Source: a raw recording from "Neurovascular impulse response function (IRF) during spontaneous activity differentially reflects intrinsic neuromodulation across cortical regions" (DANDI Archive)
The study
The authors image dorsal cortex of awake, head-fixed mice by wide-field microscopy with four illumination colours, recording neuronal calcium, a neuromodulator (norepinephrine or acetylcholine) and hemoglobin together, plus pupil, whisking and body movement.

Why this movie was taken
One of many spontaneous-activity runs, collected to relate neuronal activity to blood signals across arousal states and cortical regions. Male Thy1-jRGECO1a mouse, acetylcholine sensor, no stimulus. One hemisphere, front up, midline at right. Panels, left to right: calcium (jRGECO1a dF/F, -4.6 to +13.5%), acetylcholine (GRAB-ACh dF/F, -1.1 to +7.8%), total hemoglobin change (blood volume, -3 to +8 uM), deoxyhemoglobin change (-7.3 to +5.4 uM); brighter means more. Clip 0-37.4 s, 188 frames, about 0.2 s each (two 10 Hz frames averaged), from the half of the run with most variable pupil. Pupil (fraction of eye diameter; run median 0.54): about 0.50 until 7.5 s, 0.61-0.65 at 9-25.5 s, 0.56 at 25.5-31.5 s, then up to 0.68. Whisking mostly 0.05-0.13, highest (0.24) at 31.5-33 s. Smoothed; single cells not resolved; spatial scale unknown; motion and bleaching uncorrected. Vessel outlines or dimming in panels 1-2 can be artefacts.

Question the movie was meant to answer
How do calcium, acetylcholine and hemoglobin vary over space and time during spontaneous activity, and does their relation depend on arousal or region?

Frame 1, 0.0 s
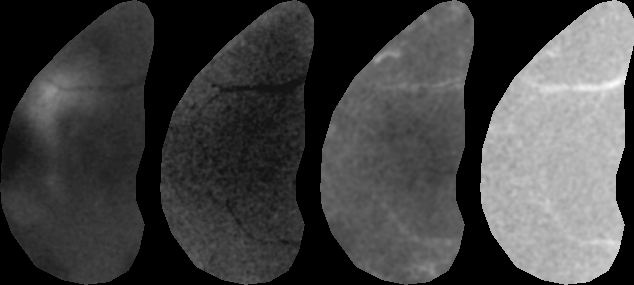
The system is one hemisphere of awake mouse dorsal cortex, where neurons, neuromodulatory input and blood supply interact. jRGECO1a reports pooled calcium, and hence activity, in Thy1-expressing neurons, mainly excitatory pyramidal cells. The GRAB sensor reports extracellular acetylcholine, which is known to come largely from basal forebrain axons and to rise with arousal. Active neurons and their neighbours normally dilate arterioles within a second or so. Blood volume then rises and, because inflow outpaces oxygen use, deoxyhemoglobin falls. With no stimulus, the experiment asks how these signals follow one another as arousal drifts and whether regions differ.

The mouse starts at fairly low arousal, with its pupil slightly below the run median, and acetylcholine is low across most of the cortex, least in the central and medial part. Neurons are nonetheless locally active: calcium is high in an anterolateral focus, probably lateral sensorimotor cortex, beside a quieter lateral patch. Blood volume shows no matching focus, perhaps because the vascular response lags. Deoxyhemoglobin is fairly high throughout, consistent with little current hyperemia. It is highest in a vessel running to the midline, probably a vein draining toward the sagittal sinus; its dark outline in the acetylcholine panel is likely absorption by blood, not less transmitter.

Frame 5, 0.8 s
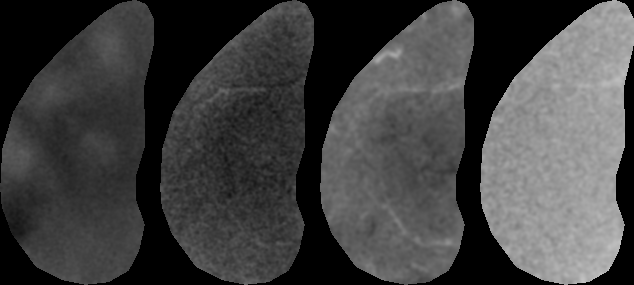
The cortex moves activity between areas within fractions of a second, while the blood signals change more broadly. The anterolateral calcium focus fades within about 0.2 s, and activity then appears farther back along lateral cortex. This could be a travelling wave or successive activation of connected areas. A trough deepens just medial to the old focus by 0.6 s, probably from brief withdrawal of excitation or local inhibition. By 0.8 s the once-quiet lateral patch is active, with weaker patches in central and medial frontal cortex.

Deoxyhemoglobin falls across the whole hemisphere and in the draining vein, with only a slight rise in blood volume. Oxygenated inflow is therefore probably washing it out, driven by earlier activity or a global vascular influence rather than by this one focus. Acetylcholine rises slightly and diffusely, without following the calcium patches. Its vein outline switches from dark to partly bright as venous deoxyhemoglobin falls, supporting a blood artefact, which may also contribute to the diffuse rise.

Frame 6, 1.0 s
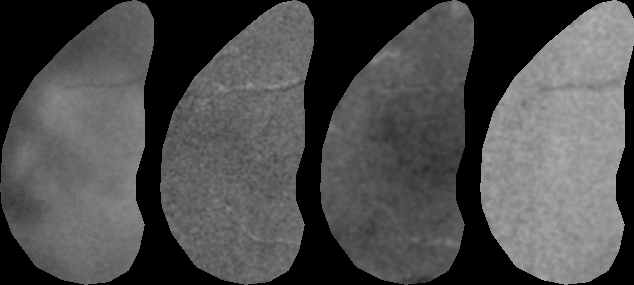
Neurons across most of the hemisphere are becoming active together, so the local patches give way to a broad wave of excitation. Within 0.2 s calcium climbs through central, medial and posterior cortex, while frontal cortex ahead of the draining vein loses its medial patch and a posterolateral patch stays quiet. Such rapid, regional recruitment probably reflects shared cortical or thalamic drive, though arousal could contribute.

Acetylcholine also rises almost everywhere, including the frontal cortex left out of the calcium wave, so it does not simply mirror local firing. Basal forebrain release is possible, but blood volume falls at the same moment, and reduced light absorption could lift both fluorescence signals.

That fall, deepest centrally and medially, is too fast to be a vascular response to this activity; pulsation, breathing or motion are possible causes. Tissue deoxyhemoglobin barely changes although the vein's falls, so this step does not strengthen the earlier idea of oxygenated inflow.

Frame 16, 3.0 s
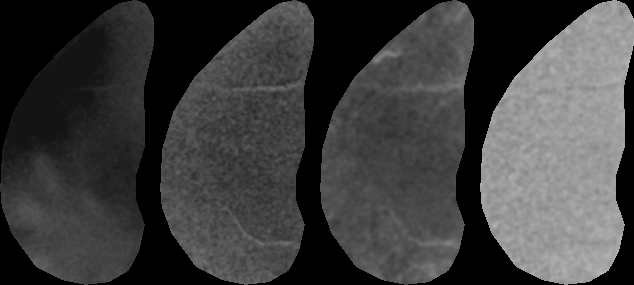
Cortical neurons pass from broad excitation into widespread quiet, ending area by area. The wave peaks at 1.2 s over central, medial and posterior cortex and largely holds there until about 1.6 s; centrally and medially it is gone by 2.0 s, as lateral cortex becomes the strongest site. That focus contracts backward by 2.6 s. Anterolateral cortex reaches the display floor by 2.8 s, and at 3.0 s only weak posterolateral activity is left. With the pupil still fairly small, this resembles the slow active and silent alternation known from quiet wakefulness, probably through loss of recurrent excitation or added inhibition.

Blood volume recovers from its central dip and peaks at 2.0–2.2 s, roughly a second after the wave; deoxyhemoglobin is lowest at 2.4 s, especially in the vein. This order fits hyperemia after the broad wave. By 3.0 s, however, volume has fallen below its level before the wave and deoxyhemoglobin has fully rebounded, perhaps too fast for neurovascular coupling alone.

Acetylcholine peaks with calcium at 1.2 s and then falls in steps to about a third of that by 3.0 s. Release accompanying the wave is possible, though blood volume was low at the peak. Acetylcholine-panel vessels stay bright although their blood volume is raised, so simple absorption cannot explain them; hemoglobin overcorrection is possible.

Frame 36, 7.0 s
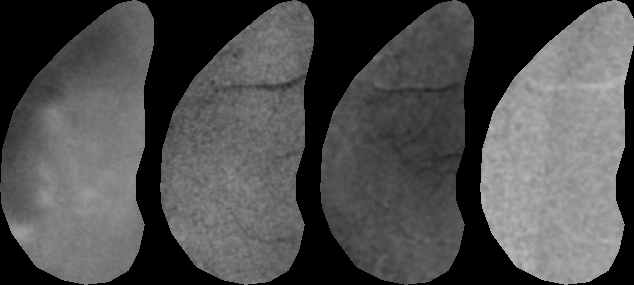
The cortex keeps alternating between patchy and widespread excitation. A weaker broad wave comes about 3 s after the first, and a stronger one is building at 7.0 s. Lateral neurons recover first, at 3.6–4.0 s. At 4.4–4.8 s calcium rises in central, medial and posterior cortex, to about 60% of the first wave's central-medial peak. Activity then shrinks to an anterolateral focus (5.6 s) and a central-posterior one (6.4 s). A strong lateral burst at 6.6 s gives way to the central and medial wave, which spares most of the lateral edge. Recurring recruitment probably reflects shared corticothalamic drive.

Deoxyhemoglobin climbs to its highest level so far at 3.8–4.0 s, most in the frontal vein, after the silence at 3.0 s. It is already falling, and blood volume rising, by 4.2 s, before the 4.4 s wave. That wave therefore cannot have started the cycle; the lateral firing at 3.6–4.0 s or vasomotion could have. The wave may still help keep volume up at 5.0–5.6 s, before it drops by 7.0 s. The earlier central dip at 1.0 s may belong to such a cycle rather than to pulsation.

Acetylcholine steps up with both waves, from about 0.1 to 1.8% by 4.8 s and from 0.8 to 2.1% by 7.0 s. Release may thus accompany broad firing even at a small pupil, but falling deoxyhemoglobin in the first case and low blood volume in the second could contribute.

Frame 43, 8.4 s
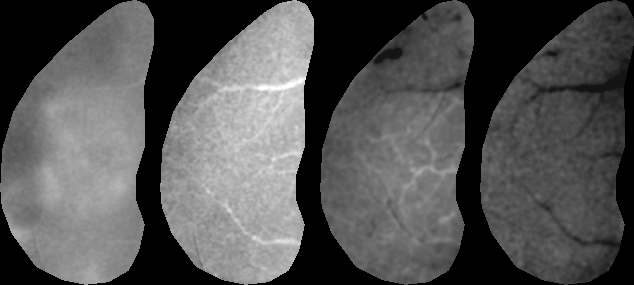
The cortex appears to enter a higher-arousal state, with neurons, acetylcholine and vessels changing together as the pupil widens. Central-medial calcium strengthens to about 7.4 s, then eases into sustained, broad activity instead of collapsing as after earlier waves; the lateral edge stays quiet. Paired light and dark vessel edges at 7.2–7.6 s suggest the brain shifted, possibly with body movement.

Acetylcholine keeps climbing almost without a break from its rise at 7.0 s, from about 2 to 4.6% by 8.4 s, most in frontal, central and medial cortex. Basal forebrain release probably contributes: the climb began before deoxyhemoglobin fell, and it continued after blood volume rose, which should dim fluorescence. In other mice cholinergic axons activate sharply at the onset of facial movement (PMC10238096), so the rise at 7.0 s was probably the start of this one. The bright veins remain a likely hemoglobin-correction artefact, and falling deoxyhemoglobin may inflate the later part.

Deoxyhemoglobin drops steeply by 7.4 s, while the brain is moving and before blood volume rises, so that first step is weak evidence of inflow. At 7.8 s blood volume increases across most of the hemisphere, and by 8.2 s a branching central-medial vessel tree stands out, probably dilating pial arteries, as deoxyhemoglobin falls further, especially in veins. Oxygenated inflow is then probably outpacing oxygen use, driven by the wave, arousal or both.

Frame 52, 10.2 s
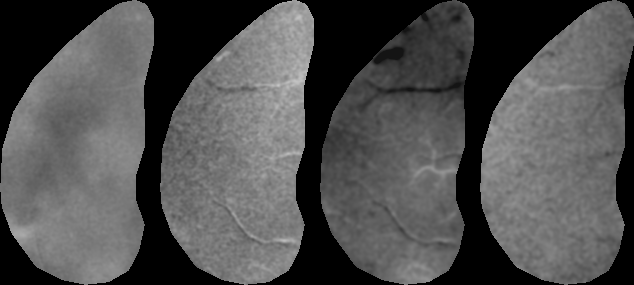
The neuronal excitation that began near 7 s reaches its peak and then ebbs slowly, without collapsing, while the pupil is wide. At 8.6–8.8 s calcium is highest in an oblique central-to-medial band and a separate lateral patch, probably sensorimotor areas. By 9.2 s it is strongest medially and by 9.6 s it shrinks there. At 10.0 s mean calcium is still about twice the peak of the first small-pupil wave; a central-lateral trough opens at 10.2 s. The sustained activity of 8.4 s has therefore continued, with a peak on top. Paired vessel edges at 9.0 s suggest movement, so sensorimotor drive may have contributed.

Acetylcholine peaks near 8.8 s at about 5%, drops at 9.0 s and then holds near 4% until 10.0 s, lowest laterally. This looks like a pulse followed by a plateau. The first drop falls in a movement frame and precedes the rebound of deoxyhemoglobin, so blood correction does not readily explain it, though it may shape the plateau.

Deoxyhemoglobin rebounds abruptly across tissue at 9.2 s, just after the movement. The frontal vein recovers from its lateral end first and its midline end last, supporting drainage toward the sagittal sinus. A medial pial branch, probably arterial, stays dilated as blood volume declines frontally and laterally, and the cortex around it is still firing, as regional coupling predicts.

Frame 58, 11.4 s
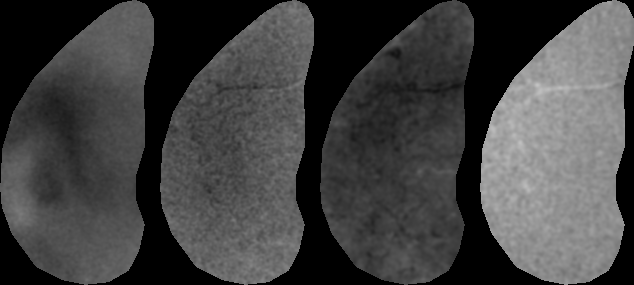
The period of raised firing ends within about a second, and its hyperemia ends with it, although the pupil remains wide. At 10.4 s neurons still reach their level of 10.0 s, in a posterolateral patch and an oblique central-lateral band. Calcium then falls step by step; a lateral focus at 10.8 s fades within about 0.2 s. The trough deepens from anterolateral cortex backward, leaving only a posterolateral strip active by 11.4 s. Reduced recurrent excitation or added inhibition could explain this, so a wide pupil does not ensure sustained firing.

Blood volume drops across the hemisphere while deoxyhemoglobin rises, suggesting that oxygenated inflow is falling faster than oxygen use. The medial, probably arterial branch fades last, mainly at 11.0–11.4 s, about 0.6 s after local firing declined. This fits delayed neurovascular coupling, though arousal-linked norepinephrine can also constrict vessels.

Acetylcholine holds near 4% at 10.4 s, then falls in step with calcium, most in central-lateral cortex. Less blood should brighten raw fluorescence, so the fall probably reflects reduced release and clearance, although hemoglobin overcorrection could mimic it.

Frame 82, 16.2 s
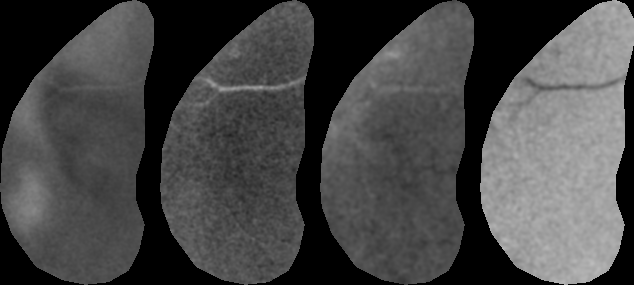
The cortical circulation overshoots from hyperemia into a brief low-volume phase, then recovers, although the pupil stays wide. Blood volume is lowest at 12.0–12.2 s, and deoxyhemoglobin keeps climbing to its highest level so far at 12.6–12.8 s, in tissue, the frontal vein and a posterior vein, so oxygen extraction is probably outpacing inflow. Reduced firing, post-hyperemic undershoot or norepinephrine-driven constriction could each cause this. By 13.0 s blood volume is recovering, most laterally, but deoxyhemoglobin stays high, as expected if fresh blood needs time to clear veins. Tissue deoxyhemoglobin drops by 13.8 s, and by 16.2 s the frontal vein and its lateral tributaries are low.

Neuronal activity stays mainly lateral apart from a brief, weak central-medial rise at 12.8 s. It is strong at 13.8 s, gives way to a lateral trough by 15.4 s, bursts again at 15.8 s and is left posterolaterally by 16.2 s. Frontolateral blood volume stays above central levels, fitting regional coupling, though its rise began before the 13.8 s activity.

Acetylcholine's dip, deepest at 12.6 s, mirrors deoxyhemoglobin, so it is largely suspect. Central acetylcholine nevertheless stays low after deoxyhemoglobin recovers, supporting reduced release in this quieter state, though recovered blood volume may contribute.

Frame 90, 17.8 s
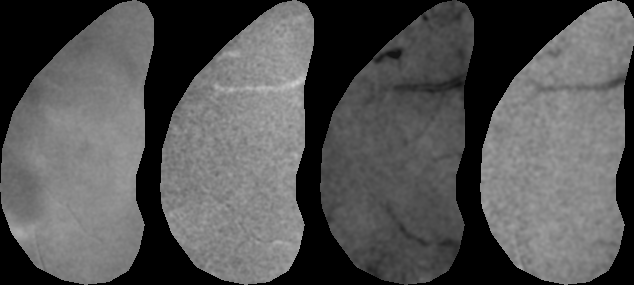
Cortical neurons now alternate between lateral and central-medial excitation about once a second. As the posterolateral focus fades, a central-medial band activates by 16.8 s beside a deep lateral trough. Lateral cortex takes over briefly at 17.2 s, then central and posterior cortex recover by 17.6 s. By 17.8 s nearly the whole hemisphere is active except a posterolateral patch. Competing thalamocortical networks or lateral inhibition could produce this seesaw.

Acetylcholine rises hemisphere-wide at 16.4 s, falls by 17.2 s and rises again at 17.8 s, roughly following central calcium. Fast cholinergic release is possible. However, each jump coincides with abrupt loss of blood-volume signal in pial vessels, and doubled vessel edges at 17.8 s suggest brain movement, so an optical contribution is likely. The low central level at 16.2 s was therefore weaker evidence for clearance than I suggested.

Tissue deoxyhemoglobin drifts down while the frontal vein loses contrast, consistent with continuing oxygenated supply, although blood volume does not rise to support hyperemia.

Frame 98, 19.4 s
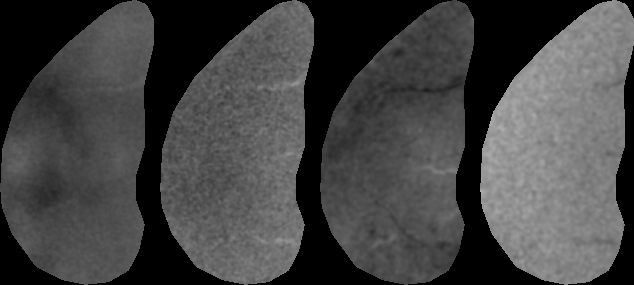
Cortical neurons end the broad wave with one last burst, and a short hyperemia follows. Calcium peaks at 18.2 s across central, medial and posterior cortex, strongest in two patches bordering a quiet lateral strip. It then collapses across the hemisphere by 18.8 s, probably as recurrent excitation fails or inhibition grows. Lateral cortex fires briefly at 19.0–19.2 s and fades within about 0.2 s, continuing the alternation.

Tissue blood volume rises from 18.2 s and stays raised at 18.4–18.8 s. It is fullest at 18.8 s in the same medial, probably arterial tree that filled after 8.0 s, as tissue and venous deoxyhemoglobin reach their low. The tree lags the calcium peak by about 0.6 s, which supports neurovascular coupling, so the hyperemia missing at 17.8 s was probably only delayed. By 19.4 s blood volume drops and tissue and venous deoxyhemoglobin climb, suggesting inflow falls below oxygen demand; this speed leaves vasomotion possible.

Acetylcholine is highest with the wave at 17.8–18.2 s, dips at 18.6 s, partly recovers, and is low centrally and laterally by 19.4 s. Clearance is plausible, but the final drop again mirrors rising deoxyhemoglobin, so it remains suspect.

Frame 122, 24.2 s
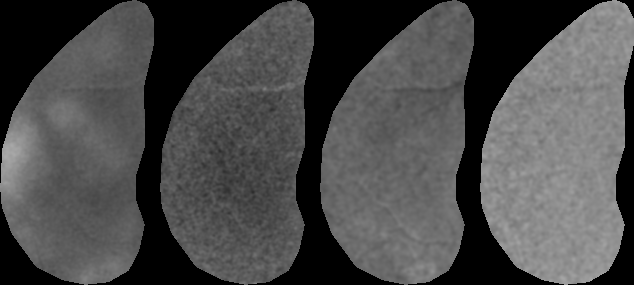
Neuronal activity is now strongest in lateral networks, while central-medial cortex joins only in brief, weaker waves at 19.6, 21.4 and 23.8 s. Calcium rises anterolaterally at 20.2 s, then a sharply bounded lateral trough opens by 21.0 s, flanked by a thin active strip. Such an edge suggests a whole cortical area, possibly sensory, being silenced by inhibition or lost thalamic drive. Lateral and anterolateral foci return at 21.8–22.4 s and fade by 23.4 s. The wave at 23.8 s covers central, medial and posterior cortex, and a strong lateral focus with a weaker, more medial patch follows it by 24.2 s.

The frontal vein carries high deoxyhemoglobin at 20.2–21.0 s, after the blood-volume drop at 19.4 s, and clears by 22.6 s, fitting delayed venous washout. Blood volume rises modestly at 22.0 s and again at 24.0–24.2 s, each within about 0.6 s of a central wave. The later rise does not match the lateral focus of 24.2 s, but it partly matches the wave of 23.8 s, as delayed coupling predicts.

Acetylcholine is modestly raised at 22.0–22.6 s, when its bright vein mirrors deoxyhemoglobin, and again with the wave at 23.6–24.0 s. It dips at 24.2 s, but a fall lasting one frame says little about release.

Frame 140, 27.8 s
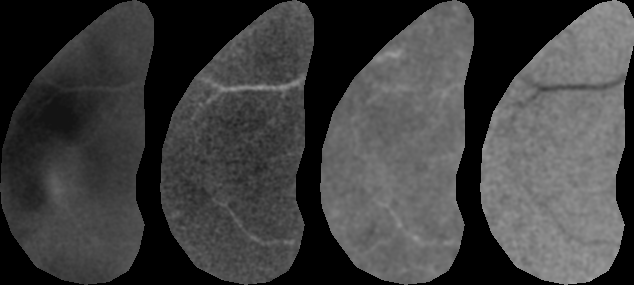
Cortical neurons regain a broad wave as the pupil narrows to 0.56, and a strong hyperemia follows. The lateral focus collapses by 24.8 s, weaker posterolateral foci appear at 25.4 s, and a lateral band is active at 26.0 s. At 26.6 s calcium rises in medial and posterior cortex beside lateral troughs, and by 26.8–27.0 s the wave covers central, medial and posterior cortex. By 27.6–27.8 s anterolateral cortex is deeply quiet, leaving one small focus behind it.

Blood volume is still raised and deoxyhemoglobin low until about 25.0 s, after the earlier wave and lateral focus. Volume then falls below baseline until 26.8 s while tissue and frontal-vein deoxyhemoglobin climb, so oxygen use probably exceeds inflow. Volume rises again from 27.0 s, peaks at 27.4 s, and the vein and its lateral tributaries clear by 27.8 s. The lag of about half a second behind the wave supports neurovascular coupling, although vasomotion or falling arousal-linked constriction could contribute.

The acetylcholine signal over the frontal vein flips dark, then bright, opposite to deoxyhemoglobin, confirming blood contamination over vessels. Tissue acetylcholine rises with the wave, from about 0.1% at 26.2 s to 1.8% at 27.0 s while deoxyhemoglobin is still high, so blood does not easily explain it and some release is plausible. It is low again at 27.8 s.

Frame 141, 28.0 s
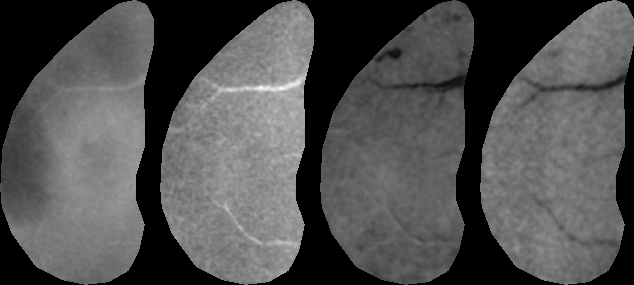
Cortical neurons are recruited into another broad wave within 0.2 s. Calcium rises across central, medial and posterior cortex and absorbs the small focus left at 27.8 s. The anterolateral trough partly refills, while the lateral edge stays quiet and medial frontal cortex lags. This regional pattern has no match in the blood panels, so much of it is probably neuronal, driven by shared corticothalamic input.

Acetylcholine jumps across the whole hemisphere, which could be a basal forebrain pulse joining the wave. However, blood volume collapses everywhere in the same step, and the frontal vein and an anterolateral frontal vessel flip from bright to dark. That is too fast for coupled constriction. Brain movement or a pressure change emptying surface vessels is more likely, and either could lift both fluorescence signals.

Deoxyhemoglobin also falls slightly in tissue and both veins, so with volume down this need not mean fresh oxygenated inflow. The hyperemia of 27.8 s is thus interrupted or masked.

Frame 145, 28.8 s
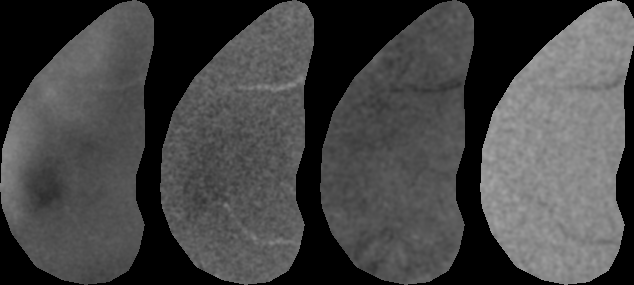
The broad wave collapses within about half a second as excitation passes to the lateral edge, resuming the lateral/central-medial seesaw. Central and medial calcium declines from 28.2 s, while anterolateral neurons become active at 28.4 s. By 28.8 s activity occupies a lateral strip and lateral frontal cortex, around a compact, deepening lateral trough. Local inhibition or lost thalamic drive could silence that area while its neighbours fire.

The hyperemia of 27.8 s has ended. Tissue blood volume stays low and deoxyhemoglobin climbs, filling in the veins' low contrast, so oxygen use probably exceeds inflow. The frontal vessels' dark blood-volume signal nearly vanishes by 28.2 s and partly returns at 28.4 s, supporting movement or a pressure transient at 28.0 s.

Acetylcholine falls in steps, lowest centrally and laterally by 28.8 s. Blood volume does not rise to dim it, so clearance is plausible, but rising deoxyhemoglobin again mirrors the fall, leaving the 28.0 s pulse uncertain.

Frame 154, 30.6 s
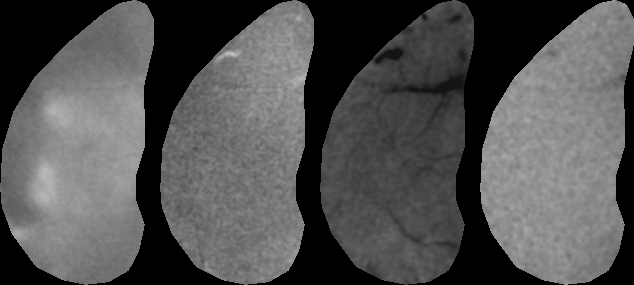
Lateral cortical networks flicker on and off while broader waves build in two steps. Calcium fills the compact lateral trough by 29.2 s, retreats to a posterolateral patch at 29.4 s and fades by 29.6 s; a lateral strip fires again at 30.0 s. At 30.2 s central-medial, frontal and posterior cortex become active together; by 30.4 s this eases and a lateral trough reopens. At 30.6 s central-medial cortex strengthens again with two intense anterolateral and lateral foci, the lateral one largely inside that trough. That area is therefore only briefly silenced, perhaps by inhibition followed by rebound or renewed thalamic drive. The foci match no vessel, so they are probably neuronal.

Acetylcholine stays low through 30.0 s, then rises across the hemisphere at 30.2 s with the first step and further by 30.6 s, before the largest pupil dilation. Release is possible, but blood-volume signal drops at the same two moments, strongly in surface vessels and slightly in tissue, and deoxyhemoglobin falls too. Venous emptying under a pressure change or brain movement could explain both, and could brighten the sensor.

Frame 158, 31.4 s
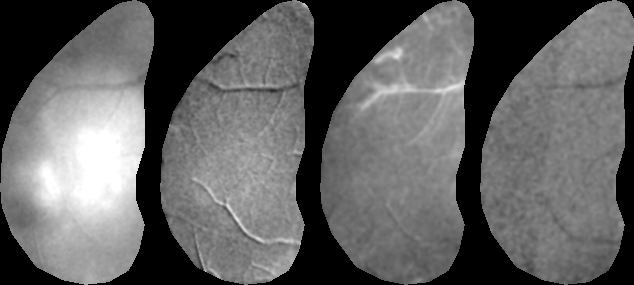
Cortical neurons build up to their strongest excitation so far, probably with the start of movement and arousal, since whisking peaks just after this and the pupil then reaches its widest. The ignition of 30.6 s does not subside: the anterolateral focus is clearest at 30.8 s and blends into rising central activity by 31.0 s, as the lateral focus weakens for a moment. Central-medial calcium climbs steadily and then jumps at 31.4 s together with lateral cortex, reaching the display ceiling medially, while frontal and posterolateral cortex lag. The smooth, regional shape argues for neurons, probably sensorimotor areas driven by thalamus or movement feedback.

Frontal surface vessels flip from empty to full by 31.0 s, peaking at 31.2 s. Deoxyhemoglobin first rises with them, as expected if veins refill after a pressure transient; this precedes the jump at 31.4 s, so coupling to that surge cannot explain it. By 31.4 s deoxyhemoglobin is low throughout, perhaps from oxygenated inflow.

Acetylcholine dips frontally at 31.2 s, when the vessels are fullest, and rises centrally by 31.4 s. The rise is compatible with release, but paired vessel edges indicate brain movement, leaving its size uncertain.

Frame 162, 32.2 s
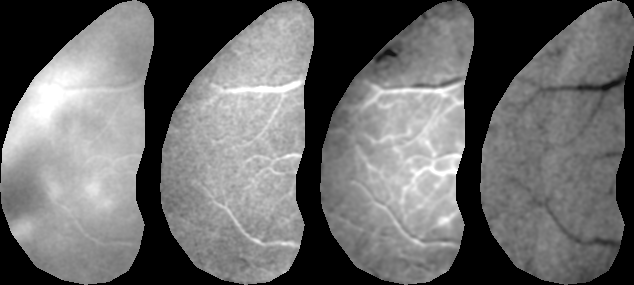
The cortex completes its arousal-linked surge, and a strong hyperemia follows while firing stays high. Calcium peaks at 31.6 s across central, medial and lateral cortex, least in frontal and posterolateral areas. The central-medial peak then declines by about a third by 32.2 s, contracting first to an oblique central band, but the cortex there remains more active than in most earlier waves. Excitation shifts into anterolateral and frontal cortex, which reach their highest levels so far by 32.2 s, beside a posterolateral trough, so mean activity falls only slightly. With whisking now highest, this handover may reflect sensorimotor drive, with inhibition trimming the central surge.

The branching medial tree, probably arterial, appears faintly at 31.6 s and fills through 32.2 s, as surrounding tissue gains blood volume and veins lose deoxyhemoglobin. It covers the cortex that surged, within about a second, supporting neurovascular coupling; arousal or movement could add to it.

Acetylcholine rises hemisphere-wide, to about 4.4%, alongside this sustained activity. Rising blood volume should dim the sensor, so basal forebrain release is more credible than at 28.0 s, although falling deoxyhemoglobin again mirrors it and hemoglobin overcorrection could exaggerate it.

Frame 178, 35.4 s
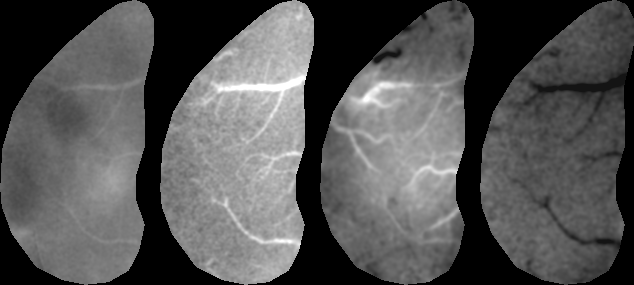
The cortex holds a high-volume, oxygen-rich state while firing stays raised, and the low deoxyhemoglobin outlasts both. The anterolateral calcium focus fades through 33.2 s, then a smooth central-medial wave forms by 33.8 s and contracts toward medial-posterior cortex. Calcium falls steadily from 34.2 s, and by 35.4 s an anterolateral trough is left beside moderate medial activity, probably through renewed inhibition or lost thalamic drive.

The medial tree is fullest at 32.8–33.6 s, before this wave could drive it, so the earlier surge, the continued firing after it or arousal is the likelier cause. Anterolateral branches, probably arterial, fill from about 32.8 s, about a second after their cortex fired, and keep their contrast as the medial tree recedes, supporting regional coupling. Deoxyhemoglobin falls steeply by 33.8–34.0 s and stays low even as blood volume halves by 35.4 s, suggesting continued oxygenated supply, with extraction reduced as firing declines.

Acetylcholine holds a plateau near 4% until 33.4 s, peaks at 34.0 s with the second wave and remains raised at 35.4 s. Frontal cortex carries as much as central-medial cortex, although its calcium is only about half as high. Sustained release fits the widening pupil, but the peak coincides with the lowest deoxyhemoglobin, so overcorrection may inflate it.

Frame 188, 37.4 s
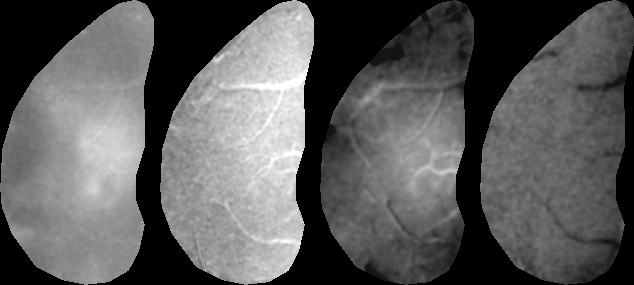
Cortical neurons recover from a partial lull into another broad wave even though arousal is high, so the wide pupil does not abolish the slow alternation. Activity returns at 35.6 s over lateral, central and medial cortex within one 0.2 s step, with a lateral strip brightest at 35.8 s as the anterolateral trough fills. Central-medial cortex then builds alone, is highest at 36.4–36.8 s and contracts medially by 37.4 s, while the lateral edge stays weak. Near-simultaneous recovery suits shared thalamic drive better than lateral recruitment of medial networks.

The anterolateral branches lose their hyperemia. The medial tree stays moderately full, slightly fuller from 36.6 s as local calcium peaks, so by 37.4 s blood volume is concentrated around it mainly because it drains elsewhere. This still matches where firing persists, although paired vessel edges and emptying frontal vessels suggest movement. The frontal vein regains deoxyhemoglobin from its lateral end, as after 9.6 s, so the oxygen-rich state is waning.

Acetylcholine stays raised at about 4–4.5% throughout. A one-frame dip at 36.8 s and a jump to 5% at 37.4 s are too brief to read as changes in release; at 37.4 s blood loss and movement could brighten the sensor. Sustained acetylcholine therefore fits the wide pupil better than any link to the wave's peak.

